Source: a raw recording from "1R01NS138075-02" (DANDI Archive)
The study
The authors ask which neural circuits underlie self-directed behaviour in mice exposed to a mirror, and how neurons of the anterior cingulate cortex (ACC) behave in such sessions. They image the ACC with a head-mounted one-photon miniscope while a camera records behaviour.

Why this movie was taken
It is one of a collection of recordings from several mice, made to relate ACC activity to mirror exposure; this excerpt was not chosen for what it shows. The adult male C57BL/6J mouse moves freely in an open box with a mirror on one wall. Neurons express GCaMP6f (brighter when calcium rises). Left panel: fluorescence. Right panel: the same field, each pixel minus its 25th percentile in the clip, so only rises above baseline show. The clip covers 59.65 s, starting 18.6 min into a 45 min recording; 6 raw frames (about 20 per s) are averaged per frame, about 0.3 s each. Contrast is fixed. The stored movie appears downsampled and background-filtered, so dark halos around bright cells are likely artefacts. No motion or bleaching correction was added; scale is uncertain and orientation may be rotated or mirrored. Behaviour is not shown and mirror approaches are not marked.

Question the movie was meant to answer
Which ACC neurons change their calcium signal during the session, when, and do any do so together?

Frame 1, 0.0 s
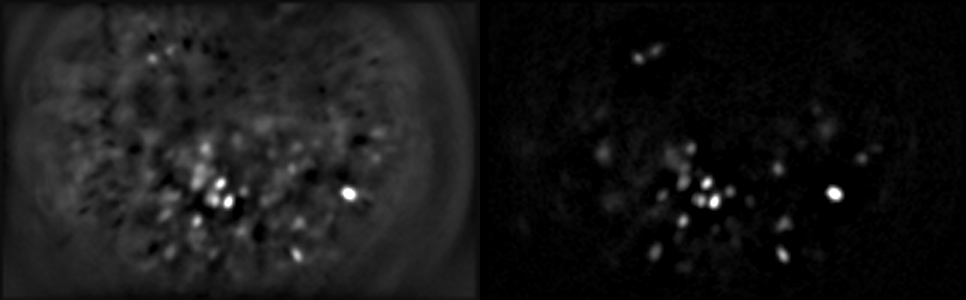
The anterior cingulate cortex is a midline frontal area where, in other work, excitatory pyramidal neurons and local interneurons combine inputs from thalamus, other cortex and limbic regions to guide attention, social and self-directed behaviour. When one of these neurons fires a burst, calcium enters through voltage-gated channels and binds GCaMP6f. The signal rises within a fraction of a second and fades over about a second or more, so each flash is a slow, smoothed trace of spiking. The experiment asks which cells become active, and which do so together, while the mouse moves freely near a mirror; nothing here tells us what it is doing.

The network is already active, but sparsely: roughly twenty compact, soma-sized spots stand above their own baselines while most of the field stays quiet. The strongest are a tight central group of three or four neighbours and one isolated cell far to its side, with a weaker pair well away from both. The neighbours may share input, but one frame cannot separate coordinated firing from overlapping decays of earlier bursts, and scattered light may couple touching cells. Fainter, blurred patches are probably deeper neurons or neuropil. Many cells elevated at the outset could also partly reflect bleaching, which later frames can test.

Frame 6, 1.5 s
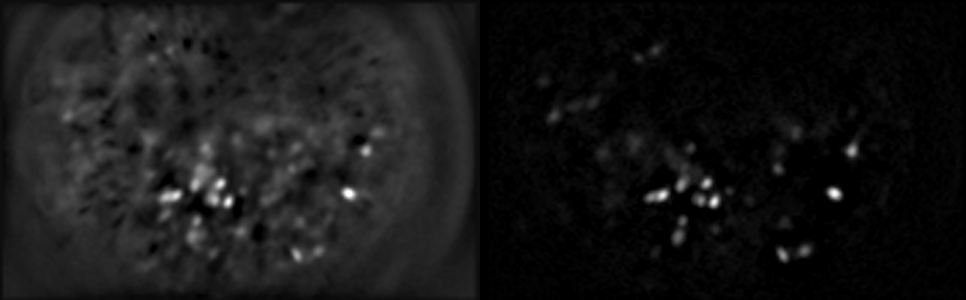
Activity is passing from one set of ACC neurons to another rather than rising or falling across the network. Most central neighbours and the isolated far cell fade gradually, as expected when firing slows and calcium is pumped out and unbinds from GCaMP6f, while several dimmer cells vanish almost completely. One neighbour above the group instead flares, about doubling by 0.6 s before falling back by 1.5 s. Meanwhile, two touching cells beside the central group brighten within about a second, and a cell below the group climbs as its immediate neighbour dims. That opposite change argues that scattered light alone does not link adjacent cells.

The recruitment is staggered. These cells and one near the lower edge begin rising early, a cell beyond the isolated one follows, and a faint set on the opposite flank appears last. In the touching pair one cell leads and rises about twice as far, so shared input is plausible, but optical mixing remains possible. Losses this fast, alongside new rises, look like calcium transients rather than bleaching.

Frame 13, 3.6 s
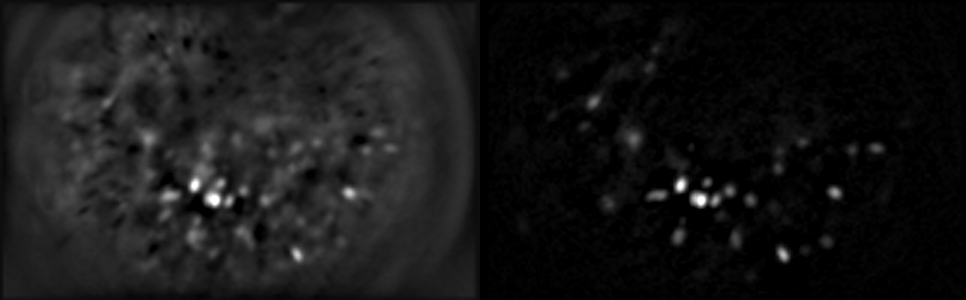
ACC activity keeps changing hands, now in two loose waves. In the first, two touching central neurons fire in succession. One climbs to become the brightest in the field by about 2.7 s and then begins to fade, while the other flares from 2.1 to 3.0 s and dips by 3.6 s. Their merged light resembles one persistently bright cell, but each follows its own course. A neuron to their side switches on, peaks near 2.4 s and decays, while a fainter one beyond it comes and goes faster. Meanwhile, the touching pair beside the group fades, one cell 0.6 s after its partner, and the isolated far cell keeps dimming.

The second wave starts around 3.0 s. Another central neuron and the cell near the lower edge, both of which had dimmed, brighten again, which points to renewed bursts. Over the same 0.6 s, new signals rise between the central group and its side neighbour, at the far edge, and on the opposite flank, where an elongated shape may be a neuronal process. Such scattered timing suggests common input more than optical spread, but one overlap could be chance. The central neighbours' divergent timing weakens the idea that they form one unit.

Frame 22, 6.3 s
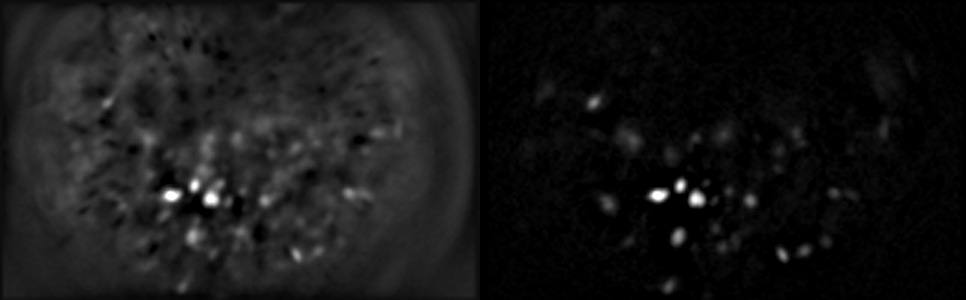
A small core of ACC neurons holds activity while cells around it take turns. Inside that core the lead passes between two touching central neurons: one surges again from 3.9 s to a peak near 5.1 s and is declining by 6.3 s, while the other loses more than half its signal. The spot that seems to stay bright is therefore two cells active in succession rather than one long burst. One soma of the elongated pair beside the group climbs over about two seconds to rival them by 6.0-6.3 s, as calcium would if bursts kept adding up. A neuron on the group's opposite side peaks around 4.8 s and falls as that cell keeps rising, so even nearby neurons follow separate schedules. The isolated far cell dims as its neighbour appears, then both fade.

Several scattered cells, including the lower-edge one, weaken by about 5 s and return within 0.6 s of one another, much as they appeared at 3.6 s. This could be a repeatedly recruited ensemble, although one repeat may be chance. Faint linear structures partly return with them, so a focus change remains possible, but the tissue moves by less than a tenth of a soma width and the returning cells then decay as calcium transients do.

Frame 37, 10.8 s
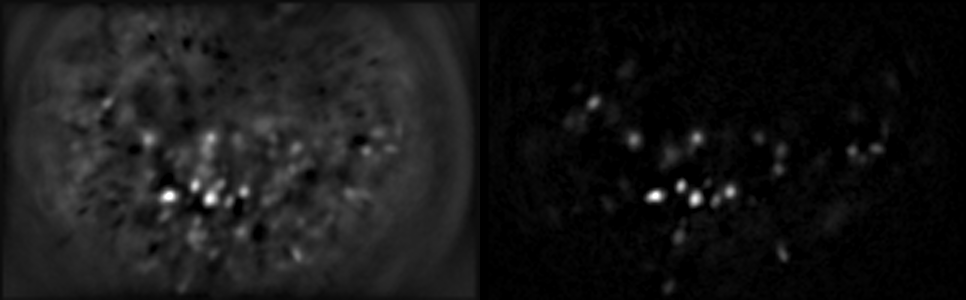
Separate sets of ACC neurons trade prominence. Two central neighbours strengthen from 7.8 s and stay strong through 8.4-9.3 s, as two neurons toward one flank and one near the lower edge also brighten; all five weaken by 10.8 s. The isolated far cell takes no part and sinks to its baseline. The elongated cell beside the group now behaves as two: one soma fades from about 7.5 s, while the one touching it dips near 9.0-9.3 s and recovers by 10.2 s. The distant members make local light scatter an unlikely explanation for the shared timing, and common input is plausible. Streaks around 7-8 s suggest some tissue movement, but it stays below a tenth of a soma width, so it could explain only faint changes.

Other neurons follow their own courses. The cell below the group fades after 7.8 s, as expected when firing wanes and calcium is cleared, while one beside the group fires twice, peaking at 9.0 s and again at 10.5-10.8 s, and another above it appears from 9.3 s. Several flank cells rise near 7.2 s, weaken, and partly return by 10.2 s. One repeat hints at an ensemble but does not establish one.

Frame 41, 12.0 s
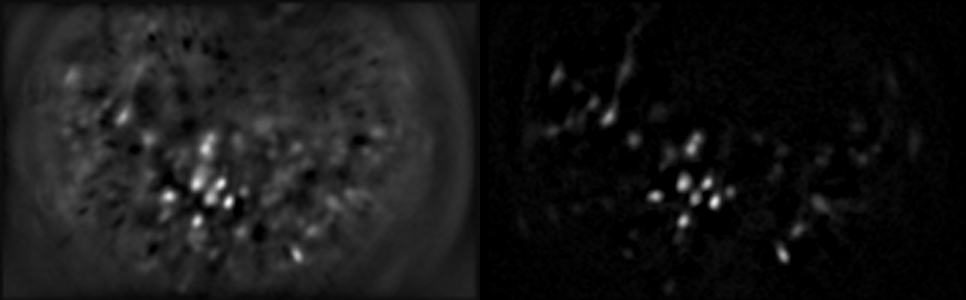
Activity shifts within the central ACC cluster: at least five neurons, including the cell below the group and one touching an already active neighbour above it, ramp up side by side. They do not start in unison; the first has been rising since about 10.2 s and the rest follow over the next second. The elongated pair, brightest at 10.8 s, and another central neuron decline. The lower-edge cell climbs over the same second, so the co-activation reaches beyond touching cells and shared input is plausible. The gradual fall of the others fits reduced firing and calcium clearance.

On one flank, a tapered cell brightens from 11.4 s and becomes continuous with a long, thin process by 12.0 s. The process brightens about 0.3 s before the soma. This may be a neuron whose dendritic calcium rises first, but a vessel edge or separate neurite remains possible. Faint streaks and cells appear on the opposite flank from 11.7 s, leaving a tilt or focus shift as a partial explanation; steady, opposite ramps among close neighbours make it a poor complete one.

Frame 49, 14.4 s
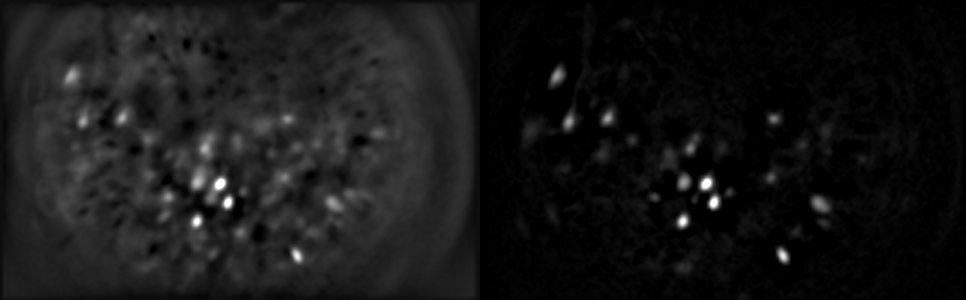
A smaller core of ACC neurons is being driven harder while its partners drop out. Two central neighbours and the cell below them climb for about three seconds, far longer than a single burst's rise, so calcium from repeated bursts is probably adding up. They peak near 13.5-14.1 s and are just starting to fade by 14.4 s, judged from their rims because their centres reach the display's ceiling. Another central cell peaks near 12.9 s and fades, and the neuron between them declines throughout. The five that ramped together therefore probably shared a start but not a duration.

On the flank, the tapered neuron peaks around 12.9 s as a second soma lights up beside it with its own thin process, roughly parallel to the first. Two such pairs make neurites, perhaps apical dendrites of pyramidal cells, more likely than a vessel edge. The first process largely fades by 13.5 s while its soma stays bright, so dendritic calcium may clear sooner, though a focus shift could also hide it.

Across the field, one neuron flares around 12.9-13.5 s, and two distant ones appear by 14.1 s as it wanes, extending the turn-taking.

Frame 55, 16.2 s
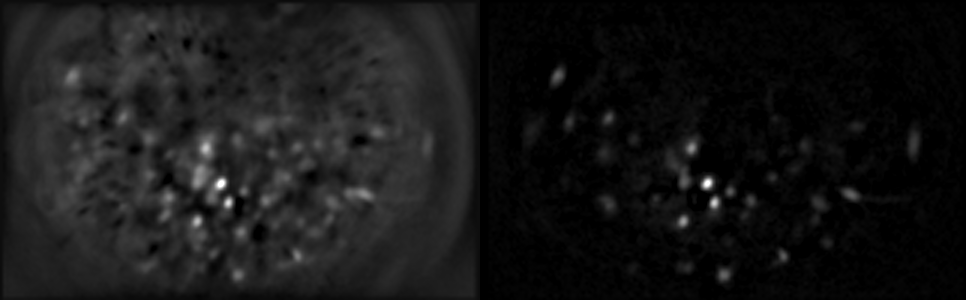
The driven core is now winding down as a whole while weaker neurons take over in sequence. The lower-flank cell and its oval neighbour fade smoothly to about a third, as expected when firing slows and calcium is cleared. The cell below the central group and the two bright central neurons each lose about two fifths to half of their signal over the same time. The brightest looks steadier only because its centre is still at the display's ceiling, so nothing here shows that it keeps firing.

Beside it, one cell peaks near 15.0 s and the next one outward near 15.6 s. Two cells are too few to call this spreading activity. The cell above the group also brightens to about 15.6 s, a far-edge cell climbs from 15.0 s, and one at the lower margin follows.

On the flank opposite the earlier neurites, a soma and a long process appear faintly together at 15.9 s, and the soma brightens sharply by 16.2 s. That pairing supports a dendrite, although a focus shift could also reveal both. The process runs nearly perpendicular to the earlier ones, so my suggestion of apical dendrites is less secure.

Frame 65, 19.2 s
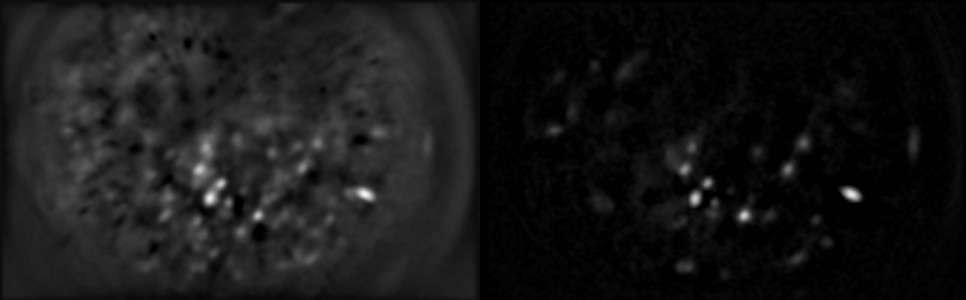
The old core keeps winding down while a new, scattered set of ACC neurons switches on. The long-bright central neuron goes on fading smoothly, as it has since about 14 s, losing half its remaining signal by 19.2 s with no sign of a new burst. On the lower flank, one cell appears by 16.8 s and takes about two seconds to fade, a fast rise and slow fall typical of a GCaMP6f transient. The process-bearing flank soma peaks around 17 s, dims, then flares again by 19.2 s without its process clearly returning. It has probably fired a second burst, with the dendrite too dim or out of focus.

Another neuron brightens from 16.8 to about 18 s with thin oblique extensions, probably neurites. Its neighbour along that line peaks earlier, dims and returns, so the two are separately active.

By 19.2 s that return coincides with the flank flare and rises in two central cells and one below them. Common input is plausible, but fading neurites and changing opposite-flank signals keep a focus shift possible.

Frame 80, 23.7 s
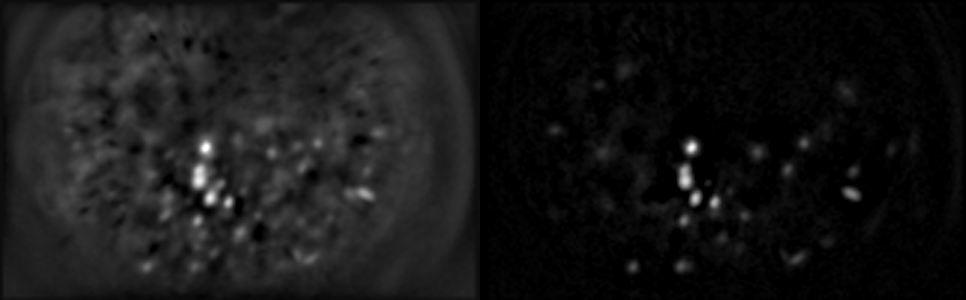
The ACC cells that lit up together near 19.2 s now separate, and a new central set takes over. The central oval neuron climbs to a peak around 21.0 s while its small neighbour fades, and the cell below them declines gradually from 20.4 s. The flank soma also fades by about half but flares again at 22.5 s, so it fires another burst on its own. They may have shared a trigger, but their later firing differed. The neuron above the group builds from about 20.1 s, dips near 22.8 s and recovers by 23.4 s, suggesting repeated bursts.

A mid-field soma brightens with a thin process around 20.7-21.6 s, and the lower-flank tapered cell with another by 22.2 s. Both processes fade before their somata, consistent with dendritic calcium, although focus remains a caveat.

From 22.8 s, two touching neurons and one across from them ramp up, joined by a lower cell by 23.7 s, just as the oval neuron falls. Faint opposite-flank cells appear at 22.8 s but mostly fade, so brief movement could explain those better than the continuing central rise. Shared input to the central recruits is plausible, though light from the touching pair may mix.

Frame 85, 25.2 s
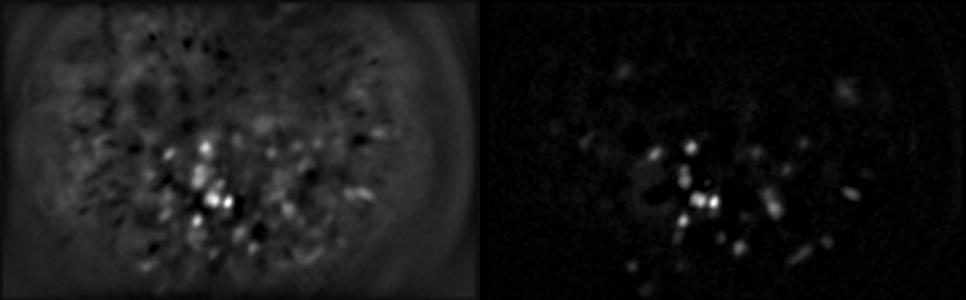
The central set that ramped up together is already splitting. The touching pair and the cell above them fade smoothly from 23.7 to 25.2 s, as expected when firing wanes and calcium is cleared, whereas the neuron across from them climbs to the brightest signal, peaks near 24.6-24.9 s and is just beginning to fall at 25.2 s. The lower cell dips slightly and then climbs again, as a second burst would produce. Any shared drive therefore probably set their onset more than their duration.

Between the brightest neuron and its oval neighbour, another cell emerges from 24.3 s as the neighbour dims. The widening, shifting signal is better explained by a second soma than by cell movement, since surrounding cells stay in place, though their light overlaps.

New recruits arrive in turn: a lateral cell from 24.0 s, a lower cell whose neighbour peaks around 24.6 s and wanes, and a mid-field elongated signal from 24.6 s, perhaps a soma with a thick process or two overlapping neurons. Two lower-edge cells fade meanwhile, so activity is redistributing, although focus could affect the faintest cells.

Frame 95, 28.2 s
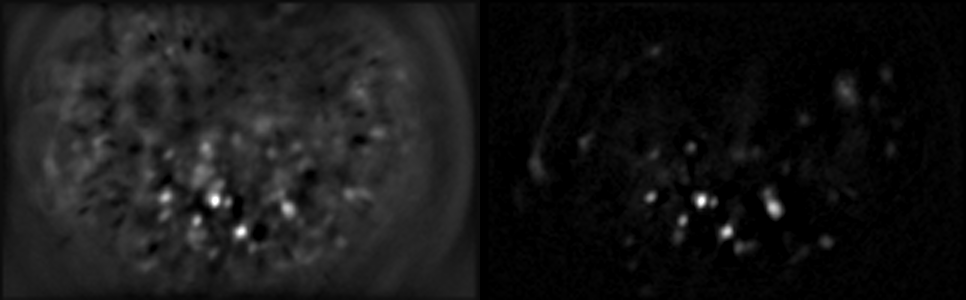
The central ACC cluster hands its strongest activity from one neuron to the one beside it. The cell that emerged between two neighbours climbs to the brightest signal by about 26.1 s and stays near that level past 27 s, probably through repeated bursts, while the former leader fades over 1-2 s as its calcium clears. The neuron below and its touching partner rise together to about 26.1 s and then wane together, so shared input is plausible, though their light may mix.

The mid-field elongated signal now looks like two overlapping neurons rather than one soma with a thick process: the upper lobe leads at 26.1 s, the lower one dominates by 28.2 s. Two more cells ramp up from about 27 s, one as its lower neighbour dims.

At the outer flank, a long curved process appears by 27.3 s, and the swelling at its end brightens by 28.2 s. This may be a neuron with active dendrite and soma, but a focus shift or vessel edge remains possible.

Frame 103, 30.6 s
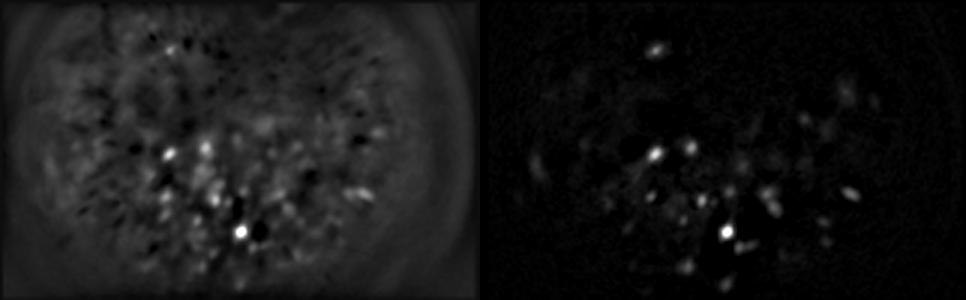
One lower central ACC neuron now becomes the most strongly driven cell as the former leader winds down. It climbs over about three seconds to a peak near 30.0 s and is only slightly dimmer at 30.6 s, a slow rise that suggests repeated bursts adding up. A short process extends from it while it brightens and is fading by 30.6 s, probably a dendrite. Its touching partner, which carries its own short sideways process, peaks near 29.4-29.7 s, but mixed light could explain part of that match. The former leader and the lower of the two overlapping mid-field neurons fade gradually as calcium clears.

Three widely separated cells brighten together by 29.1 s: one flank neuron and a smaller mid-field cell then fade, while a distant upper cell stays active. A few cells near the leader rise in the same second. Common input could set such an onset without setting duration, but independent cells could also coincide this often by chance. From 29.7 s, two neurons above the central group ramp up, joined by two lower-margin cells by 30.3-30.6 s.

The curved flank process disappears by about 29.7 s while its terminal swelling dims more slowly. That fits a dendrite and soma better than a fixed vessel edge, but a focus shift remains possible.

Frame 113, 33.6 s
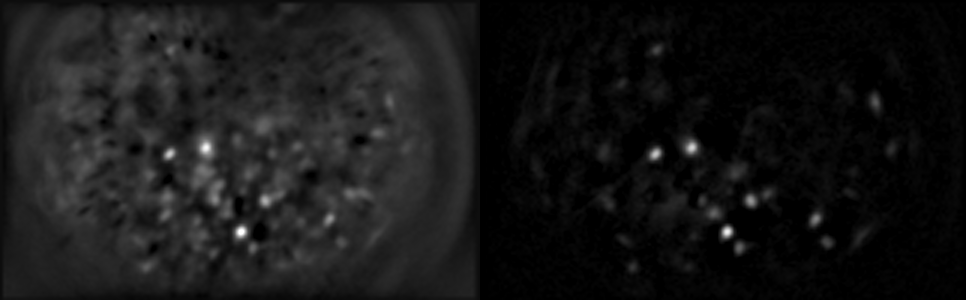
Three ACC neurons keep the strongest activity as many weaker partners drop out. The two above the central group do not share a course: one peaks near 31.2 s, while the other climbs until about 32 s. Both then decline slowly but stay bright. The lower central leader also stays bright, although its rim shows that it has been declining since about 30 s. These slow falls suggest that firing is waning rather than stopping, though calcium clearance alone could look similar. The two lower-margin cells that joined them fade by about 33 s, so any shared drive was brief.

The leader's touching partner dims with its sideways process to 32.1 s, then fires again by 32.7-33.0 s. This time the soma brightens more clearly than the process, so soma and dendrite need not brighten in proportion.

Recruitment elsewhere is staggered: one central cell dims as the next outward strengthens, and two adjacent lower-flank neurons appear by 32.1 and 33.6 s. Faint streaks on both flanks make a slight focus shift possible, but do not readily explain these stepwise onsets.

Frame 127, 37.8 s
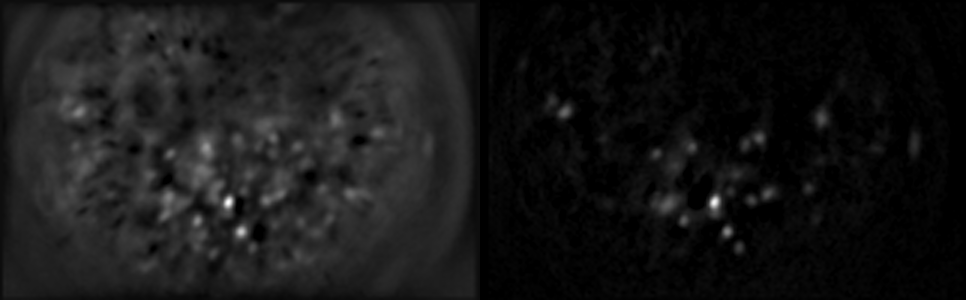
The three ACC neurons that led at 33.6 s wind down smoothly over about four seconds, which suggests waning firing and calcium clearance, while a new central set takes over. One neuron flares by 34.2 s and decays. By 35.1 s its outward partner, a cell just above the lower leader, the small cell below it, a mid-field soma and a far-edge cell have all strengthened. The leader keeps fading between two rising neighbours, so light spread cannot explain this. Shared input is plausible, though these cells decay at different rates.

The mid-field soma has a long, thin process that shows before the soma peaks and disappears by 35.7 s while the soma stays bright, again consistent with a dendrite clearing calcium sooner, unless focus shifted.

From 35.7 s, a second soma touching the cell above the leader lights up, overtakes it and becomes the brightest by 37.8 s. Meanwhile, a mid-field pair and a flank cell appear by 37.2 s, and two neighbours on the opposite flank strengthen by 37.8 s, so recruitment is widening again.

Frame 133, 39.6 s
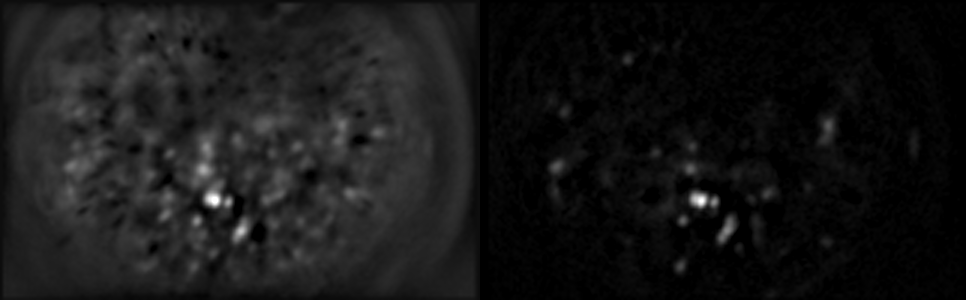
ACC activity narrows back to the lower central cluster, so the widening recruitment I noted at 37.8 s was short-lived: the mid-field pair largely fades by 38.7 s, and the two neighbours on the opposite flank dim too. Within the cluster, the brightest neuron winds down as the signal immediately beside it switches on at 38.4 s, overtakes it by about 39.3 s and is still rising at 39.6 s, probably through repeated bursts. That signal is broad and lobed, so it may combine two adjoining somata.

Around 38.4 s, a lower-margin cell and an elongated lower structure also appear, while the round neuron below the leader gains a bright extension. Shared input is plausible, but these abrupt elongated signals, coinciding with losses elsewhere, could reflect a focus shift. The lower structure fades after 38.7 s, whereas the extension keeps strengthening, suggesting a thick dendrite or an overlapping second neuron.

The flank cell brightens with a process around 39.0-39.3 s; by 39.6 s, other scattered cells join.

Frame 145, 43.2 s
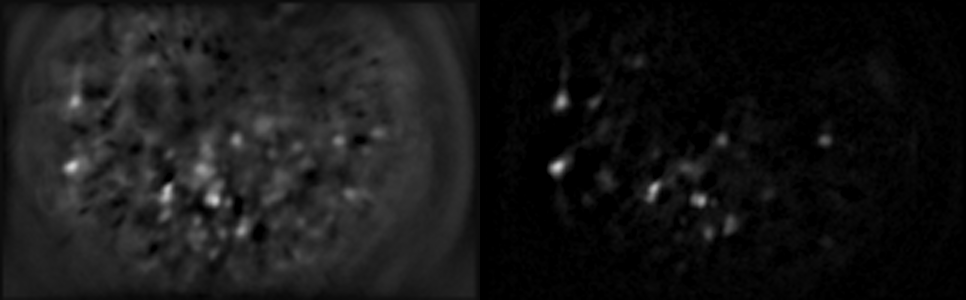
ACC activity thins to its quietest point, near 41.7 s, and then moves outward from the lower central cluster to neurons on one flank. The broad, lobed central signal peaks near 40.2-40.8 s, then loses brightness gradually over more than two seconds, as expected when firing wanes and calcium is cleared. The bright extension below it dims, flares again by 42.0 s as a rounder signal, and fades, so it is more likely a second neuron than a dendrite. On the opposite flank, a neuron flares at about the same two moments, 40.2 and 42.0 s, suggesting two separate bursts; shared input is possible, though two matches may be chance.

From about 42.0 s, two neighbouring flank somata brighten together. One was nearly silent and lights up with a long, straight process, while the other, already active around 40 s, recovers with an oblique extension. These are probably pyramidal neurons with calcium in their dendrites. Farther in, an elongated cell builds from 41.4 s and is bright and two-lobed by 43.2 s, when a cell above the central group also appears.

Shared input could recruit this set, but several neurites emerging at once make a focus shift or tilt a serious alternative for the flank.

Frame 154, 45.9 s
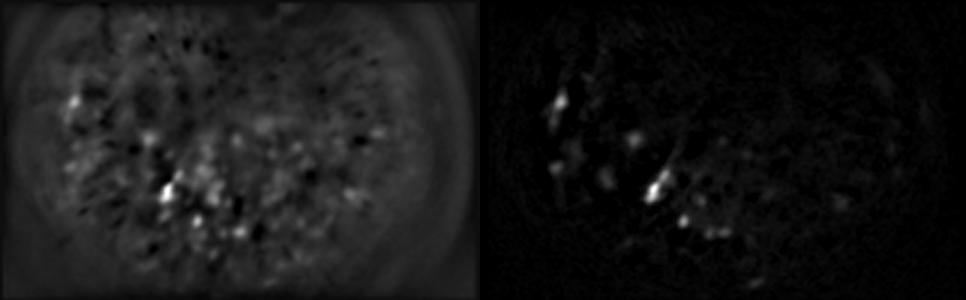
One neuron between the flank and the central ACC group now takes the strongest activity. The elongated cell climbs in two steps, pausing at about 43.8-44.4 s and rising again to a peak near 45.0-45.3 s, which suggests repeated bursts, while the lobed central signal and the lower flank neuron decay smoothly as calcium clears. A long oblique process becomes clear beside it at 45.0 s, during the second rise. This is probably its dendrite, recruited by the later burst, but focus could have revealed it. A swelling at its base, distinct by 45.6-45.9 s, may be thick proximal dendrite or a second soma.

The upper flank neuron dims to about 44.4 s, then recovers by 45.0 s, probably through a new burst. An elongated signal on its other side appears before that recovery, so it may belong to another cell.

Recruitment stays staggered: a round cell inward of the flank peaks around 44.1-44.4 s, one above it rises from 45.0 s, and one below the elongated cell from 45.3 s. Faint parallel streaks near the flank around 45 s keep a slight focus shift possible.

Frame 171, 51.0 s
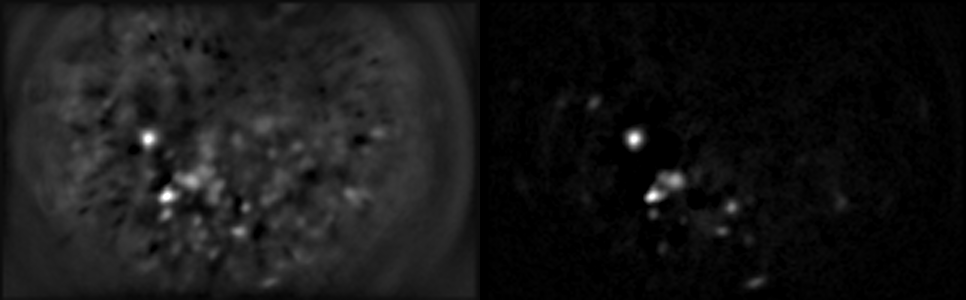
ACC activity contracts from the flank into a few inner neurons, each on its own schedule. The bright clump broadens by 46.8 s because the lead passes between cells: the elongated neuron fades from about 45.6 s while two touching somata overlapping it take over, one strong from 46.8 s and the other peaking near 48.3 s before fading. The signal that stays very bright to about 49.2 s is therefore shared by at least three cells, probably including the pair active beside the central group in the first seconds, rather than prolonged firing of one. The long process fades by 47.7 s. The swelling at its base dims at 47.7 s, then recovers without the process at 48.6 s, so it is more likely a separate soma than thick dendrite. A third patch emerges beside it from 49.2 s and outshines it by 51.0 s, probably another neighbour being recruited.

The round neuron nearer the flank dips at 48.3-48.6 s, then climbs strongly to 51.0 s, as renewed bursts would produce. That climb overlaps the new neighbour's rise across a dark gap, so shared input is possible. The upper flank neuron fades gradually, while its inward neighbour peaks near 47.7 s and decays slowly. A lower-margin cell strengthens by 49.2 s and persists.

